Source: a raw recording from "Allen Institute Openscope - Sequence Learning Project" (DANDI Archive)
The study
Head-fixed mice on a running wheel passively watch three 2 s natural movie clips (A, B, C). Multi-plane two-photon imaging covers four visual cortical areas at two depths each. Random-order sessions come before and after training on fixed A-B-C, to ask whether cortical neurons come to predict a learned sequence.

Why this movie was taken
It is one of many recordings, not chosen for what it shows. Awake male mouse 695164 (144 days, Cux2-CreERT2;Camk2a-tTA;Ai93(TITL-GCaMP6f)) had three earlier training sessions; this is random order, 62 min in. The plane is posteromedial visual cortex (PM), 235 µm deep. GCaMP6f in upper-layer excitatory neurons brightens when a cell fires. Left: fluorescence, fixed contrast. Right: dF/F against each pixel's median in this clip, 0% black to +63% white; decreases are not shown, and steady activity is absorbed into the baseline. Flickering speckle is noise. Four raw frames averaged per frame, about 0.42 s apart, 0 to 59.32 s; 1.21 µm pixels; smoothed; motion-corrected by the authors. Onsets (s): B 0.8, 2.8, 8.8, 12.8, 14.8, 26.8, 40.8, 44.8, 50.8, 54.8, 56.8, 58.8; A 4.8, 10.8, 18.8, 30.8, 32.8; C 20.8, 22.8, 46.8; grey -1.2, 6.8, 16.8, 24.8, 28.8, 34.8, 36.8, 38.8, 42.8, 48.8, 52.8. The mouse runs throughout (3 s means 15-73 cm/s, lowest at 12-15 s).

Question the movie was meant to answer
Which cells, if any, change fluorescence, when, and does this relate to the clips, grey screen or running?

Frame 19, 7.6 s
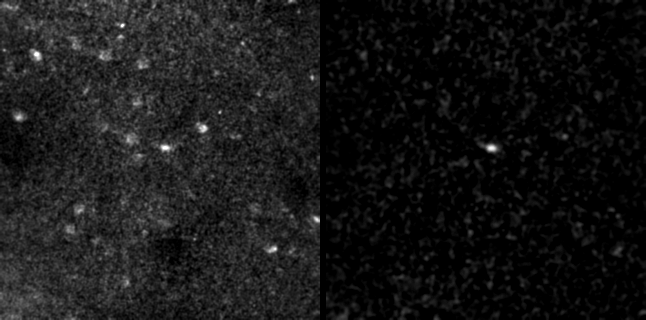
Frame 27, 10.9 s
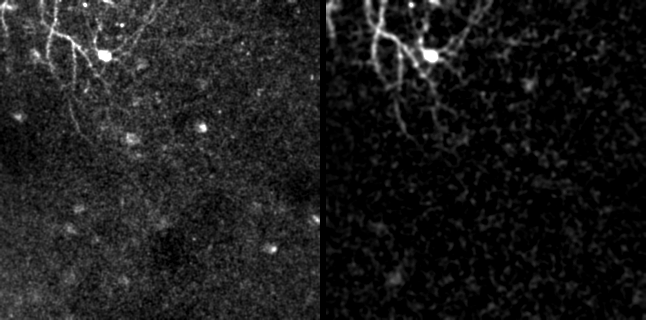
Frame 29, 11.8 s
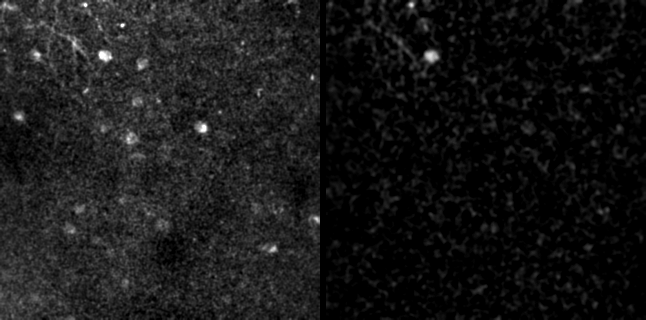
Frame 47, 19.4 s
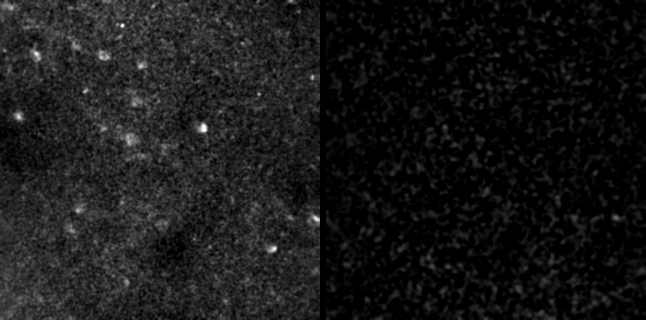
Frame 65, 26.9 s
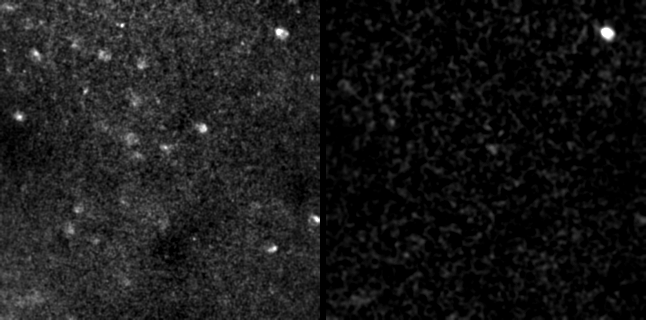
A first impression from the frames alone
A cell rises at the end of every A not followed by B, and stays quiet at the one A-to-B switch. Seen: this soma rises at 20.6-21.5 s (A to C), 32.8 s (A to A) and 34.5-35.8 s (A to grey). The 6.7 s frame shows a weaker rise at the same place (A to grey), so my summary's three of five As should probably be four of five. The missing case is 12.8 s, the only A followed by B, where it was quiet while the small soma just above it fired (13.0-13.9 s). The mouse had been trained on A-B-C, so B is the expected successor. Inference: the pattern is what a violation or omission signal would look like, with the small cell active at the expected switch. Plainer reading: late-A drive that fails once in five, and the one miss falling on A-to-B has a chance of 1 in 5. Against violation: some rises seem to begin before the switch, the cell also fired early in B at 27.3 s, and the small cell also fired in a C-to-C pair (23.1 s). Timing is open, because each frame averages about 0.42 s and the 6.7, 20.6 and 34.5 s frames may straddle the switch.

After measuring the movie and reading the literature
Cell active at clip A's end skips once
One visual-cortex cell lit up clearly at three, and weakly at a fourth, of five endings of film clip A; its silence at the one ending followed by the expected clip B is best read as a missed response, because five days earlier the same cell rose at some A-to-B switches and missed others.

The test that would decide this, many A-to-B switches against other A endings after training, cannot be run: the excerpt holds one A-to-B trial.

What is seen is one PM cell. Its brightness rises clearly at 3 of 5 endings of clip A (to C, to A, to grey), weakly at a fourth (to grey at 6.8 s, no larger than the best of the non-A endings that fail the test), and not at the one followed by B. Of 24 other clip endings, 1 gives a comparable rise. A preference for A endings is likely real (p 0.002 and 0.014, post hoc), but the cell also fires within B and C.

The violation reading is not supported. Another movie shows the same plane in the same mouse five days earlier, in its first training session, and nine landmarks place this cell on a matching soma. There B always follows A. After an initial 18 s of near-continuous bursting, the cell rose at 3 of 7 A-to-B switches (28.8, 40.8, 52.8 s; 4 of 7 with other neuropil settings), weakly at 46.8 s, and was silent at 22.8 and 34.8 s; B-to-C endings gave 0 of 7. It can therefore fire when the successor is the ordered one, and it often misses. One miss among five later trials needs no special cause, and its falling on the single A-to-B trial is a one-in-five event (inference).

Several measurements complicate this. On day 1, 3 of 7 C-to-A switches also gave smaller rises, and the phase average peaked just after B began, so the cell may be broadly active from A into B rather than tuned only to late A. Not all day-1 rises preceded the switch. Training could have changed the cell. The bursts could be only loosely tied to the clips.

Timing weighs against a successor signal where it can be read: at 34.8 s the rise began before the switch, when a randomly ordered successor was unknown. At A-to-B no rise had started, so nothing visible was cut off by B. That trial also fell in the slowest running, though the cell rose on day 1 with the wheel still (metadata). Why it missed is untested.

The small neighbouring cell is not specific to B: its other large event is in C. No peak among 249 in four other random-order movies repeated the pattern.

Sparse, timed, unreliable natural-movie responses are known (nearest, PMC8397750; with AM-PM movie tuning in PMC10619982), and V1 sequence training gave omission but no significant substitution responses (PMC10849505). Nothing new remains beyond one example cell.

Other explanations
1. Learned violation or omission signal, about 4%. For: 3 clear and 1 weak of 4 non-B ends, 0 of 1 B end. Against: rise before the switch at 34.8 s; firing in B and C; the same cell rose at 3 of 7 expected A-to-B switches on day 1; n=1. Not excluded: a change produced by the later training.
2. Behavioural state contributed to the miss, about 15% (compatible with the best explanation). For: 12.8 s lies at the slowest running (15 cm/s, metadata), and 7 of 22 cells correlate with running at -0.5 or below. Against: this cell's own r is 0.28, and on day 1 it rose at 28.8, 40.8 and 52.8 s with 3 s mean wheel speed 0 (metadata).
3. Bursts unrelated to clip A, about 14%. For: firing elsewhere, modest post hoc p values, choice among 64 active peaks, bursts spread over A and early B on day 1. Against: association with A ends in both movies.
4. Artefact, about 2%: see tests in tried_and_rejected.
5. Small cell as an A-to-B cell, under 3%: second large event in C; at its mapped site it is visible in A (3.4 s, partly neighbour halo) and C (49.2 s) on day 1.

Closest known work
Nearest: PMC8397750 (opened, passages): mouse V1 L2/3 cells answer repeated natural movie clips with sparse, well-timed but stochastic episodes whose gain varies. Same: occasional clip-timed episodes over days. Differs: V1, GCaMP6s, one clip. Left as new: nothing beyond one PM example.
PMC10849505 (opened, passages): after ABCD training, V1 L2/3 shows raised activity on omission, no significant substitution response. Same: trained sequence, L2/3. Differs: V1, 250 ms gratings.
PMC10619982 (opened, passages): movie-fields in 97% of thalamo-cortical cells, AM-PM included. Differs: 30 s movie, spiking units.
PMC9981605, PMC11787536 (not opened, openings): expectation-violation and unexpected-event signals in mouse visual cortex.

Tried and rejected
Pattern scan of active peaks: responds to at least 75% of non-B and at most 25% of B-followed A ends: 1 of 64 peaks in the main movie (this cell), 0 of 40, 29, 154 and 26 elsewhere. The reverse pattern: 14 of 64 in the main movie, 0, 0, 1 and 4 elsewhere; with one A-to-B trial such patterns come cheaply, and some peaks are probably pieces of one process.
Neuropil coefficient 0, 0.7, 1: strict training A-to-B count 4, 3, 4 of 7, so it depends on the setting.
Processing: the 4-frame average (0.42 s) cannot create the flashes or the silence but blurs onsets, so pre- or post-switch start is unsettled at 20.8 and 32.8 s. dF/F against the clip median hides steady activity and decreases; I used the left panel. Fixed contrast clips peaks. The 59 s excerpt is what leaves only one A-to-B trial and could by itself have produced the pattern. Out-of-plane motion was not measured separately; crops show no shift or blur.
Not possible: whole-session trace, pre-training random-order session.

